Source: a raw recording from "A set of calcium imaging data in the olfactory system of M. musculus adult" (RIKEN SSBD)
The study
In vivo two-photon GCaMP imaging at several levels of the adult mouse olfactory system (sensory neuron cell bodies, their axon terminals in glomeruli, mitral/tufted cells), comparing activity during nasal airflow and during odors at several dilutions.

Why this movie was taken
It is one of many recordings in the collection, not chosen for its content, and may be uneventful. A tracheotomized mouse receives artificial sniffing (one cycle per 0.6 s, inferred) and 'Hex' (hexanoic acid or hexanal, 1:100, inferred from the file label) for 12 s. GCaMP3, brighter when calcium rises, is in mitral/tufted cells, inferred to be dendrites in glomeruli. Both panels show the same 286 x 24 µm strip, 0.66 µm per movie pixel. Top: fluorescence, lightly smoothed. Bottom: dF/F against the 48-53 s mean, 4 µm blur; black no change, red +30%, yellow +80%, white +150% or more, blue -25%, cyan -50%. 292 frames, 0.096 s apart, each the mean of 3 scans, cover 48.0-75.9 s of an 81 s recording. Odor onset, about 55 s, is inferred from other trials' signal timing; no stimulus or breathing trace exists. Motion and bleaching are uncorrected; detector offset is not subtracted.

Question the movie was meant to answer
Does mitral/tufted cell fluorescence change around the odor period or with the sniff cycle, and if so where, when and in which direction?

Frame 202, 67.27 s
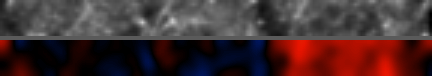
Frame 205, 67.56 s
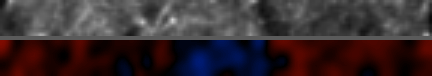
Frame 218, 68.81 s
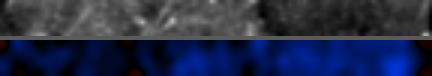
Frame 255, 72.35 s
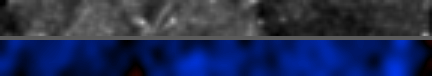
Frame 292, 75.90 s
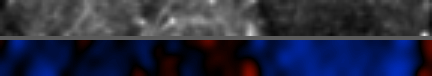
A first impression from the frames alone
After odor, the best-responding tufts lose resting signal and sniff-paced swing together, as if a tonic airflow drive had been removed. Seen: after offset the signal beyond the border settles about 11-16% below the pre-odor mean, near 20% at the far end, with no recovery in about 8 s. Its sniff ripple falls from about 4% to 1.5% of local light, while the first neuropil keeps pulsing. From the noted values (about 42, 20, 6, 0 and -9% between 66.99 and 68.43 s), the fall looks roughly like one relaxation toward that low floor, with no separate late dip. Inference: the pre-odor level may include calcium held up by airflow-driven input, and adaptation or lasting inhibition removes both mean and ripple. Bleaching alone would not shrink the fractional ripple. Caution: this region had already dipped to about -10% near 52.2 s, so the 48-53 s baseline makes the undershoot look larger. The notes say four trials agree.

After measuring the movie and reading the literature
After odor, resting glow and sniff pulses drop
In four of four repeats in one mouse-brain field, the patch of olfactory-bulb output dendrites that responded most to a 12-second odor became dimmer afterwards than before it and kept only about a third of its pulsing with each artificial sniff, while two neighboring patches changed less.

The decisive tests, stopping airflow before odor, a blank trial and imaging sensory axons, could not be run, so the cause below is inference. All counts are trials of one field and one odor.

Mitral and tufted cells send dendritic tufts into glomeruli, where sensory axons contact them. Here an artificially sniffing mouse smelled an odor for 12 s, and the region that responded most was left dimmer and flatter than before.

The observation holds in 4 of 4 trials. Beyond the border, light after odor sits 10-13.5% below the pre-odor mean, and the 0.6 s sniff ripple falls from 3.5-4.1% to 1.1-1.4%. Slow cycle-to-cycle wandering shrinks too. The fall is roughly one relaxation, poorly fitted in trial 12. The neighbors are not untouched: they dim 3-9% and keep about 60-75% of their ripple, though B's ripple loss is clear in only one trial. Mean recovery begins in 2 of 4 trials, with ripple rising alongside.

Simple artefacts do not explain it. Lateral motion correction changes nothing, and the ripple is back at the start of the three later trials. In main, however, the image pattern and some spots change after odor, so a focus shift there is possible; the other trials carry the claim. Scan averaging and blur act equally before and after and cannot create the loss. The excerpt hides the history before 48 s and recovery after 75.9 s. Detector offset is unknown: with the black level subtracted, the mean falls 30-38% and the fractional ripple falls only to 41-54%.

The interpretation is partly supported. Within the region, mean loss covaries with ripple loss and with the preceding odor response, although neighboring columns are not independent. This fits a temporary reduction of a sniff-coupled drive that held calcium up. Against a simple shared-drive rule, a line through pre-odor and odor data predicts about twice the ripple observed after odor, in all four trials. The estimated pedestal, 15-20% or 25-35% of baseline light, therefore depends on the model, and indicator nonlinearity may contribute. Whether the drive is airflow or ambient odor, and whether it is lost in the nose, at terminals or by inhibition, is untested.

The source paper could not be read; the record does not mention this. Nearest is PMC8059884, where tuft suppression often accompanies reduced glutamate. Odor adaptation of peripheral input (PMC4585128) and airflow-dependent basal calcium (PMC13116878) are also known. What remains is the joint loss of resting light and sniff ripple after odor in one region: a natural combination of known effects, not found in the passages I read.

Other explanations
1. Lasting inhibition in the bulb (on sensory terminals, or by granule and periglomerular cells). For: A and B also dim in 4/4 although their odor responses were smaller. Against: nothing here; sensory axons not imaged. About 0.3.
2. Indicator nonlinearity: calcium falls for any reason, such as afterhyperpolarization, and cooperative GCaMP3 (established knowledge) shows smaller pulses. For: the straight-line rule fails with ripple too small at the low end in 4/4; with the black level subtracted, the mean falls 30-38%, large enough for nonlinearity to matter. Against as sole cause: it still needs a fall in calcium below the pre-odor level. About 0.2 as main cause.
3. Weaker artificial sniff or a global state change. For: A's ripple falls in 4/4, B's clearly in 1/4. Against: a step at the border in 4/4 and the same rhythm visible in A. About 0.05 as sole cause; may contribute.
4. Bleaching, focus or motion. For: changed image pattern and spot contrast in main, mild decline of pre-odor ripple over trials. Against: ripple returns in the 3 later trials, lateral correction changes nothing in 4/4, trial 12 with little drift agrees; bleaching alone should not shrink fractional ripple. About 0.05, but axial focus is unmeasured.
5. Unsteady baseline. For: main drifts from +2.4 to -4.0% in C, and no data before 48 s are in the excerpt. Against: the other 3 baselines are flat within about 2.5%. This may inflate main; unlikely for all four.

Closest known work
Nearest opened: PMC8059884 (passages). Glutamate and calcium imaging of mitral/tufted dendrites; suppressive calcium responses often go with glutamate below baseline, attributed among others to adaptation of sensory input. Same: tuft suppression explained by lost excitatory drive. Left as new: after odor offset, joint loss of resting light and sniff ripple in one strongly responding region, 4/4 trials.
PMC4585128 (opened, passages): a 30 s odor reduces later glomerular odor responses for minutes through reduced peripheral input. Differs: tests odor responses, not resting level or ripple.
PMC13116878 (opened, passages): basal glomerular calcium depends on sensory spiking and nasal airflow; nostril plugging lowers it. Differs: awake, slow ratio imaging, odor-off measured at 10-14 min.
PMC7378796 (opened, passages): sniff-locking of sensory, mitral and tufted calcium at baseline. Differs: no post-odor change in passages read.
PMC7198493 (opened, passages): receptor neurons silenced by repeated odor or mechanical stimuli in OMP knockouts; mainly a mutant effect in slices.
PMC3610170, PMC5719977, PMC4672005, PMC6397952, PMC8369031 (opened, passages): adaptation or history effects, without this measurement in passages read. PMC8127944, PMC4219419 (opened): nothing relevant matched.
Not opened: Iwata 2017; Ghatpande & Reisert 2011 (PMC3098702, unavailable).

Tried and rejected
Motion: high-pass registration with a 1-px positive control, then corrected traces; C unchanged in 4/4. An earlier registration script failed and was replaced. Frame repeats and clipping: not the cause. Baseline drift: only main is unsteady. Off-frequency lock-in: remaining ripple is small but real. One straight mean-versus-ripple law: failed in C in 4/4, overpredicting post-odor ripple about twofold. Bleaching: disfavored by return of ripple in 3 later trials; static spots support this in trial 12 but not in main. Not rejected: axial focus change in main.
Averaging and excerpting: a mean of 3 scans (0.096 s) attenuates a 0.6 s ripple by about 4% (calculated), equally before and after. The 4 µm blur mixes light across the border and would weaken, not create, the step. Color coding is quantized but averaged over many pixels. The excerpt hides everything before 48 s and after 75.9 s, so baseline history and full recovery are unknown.

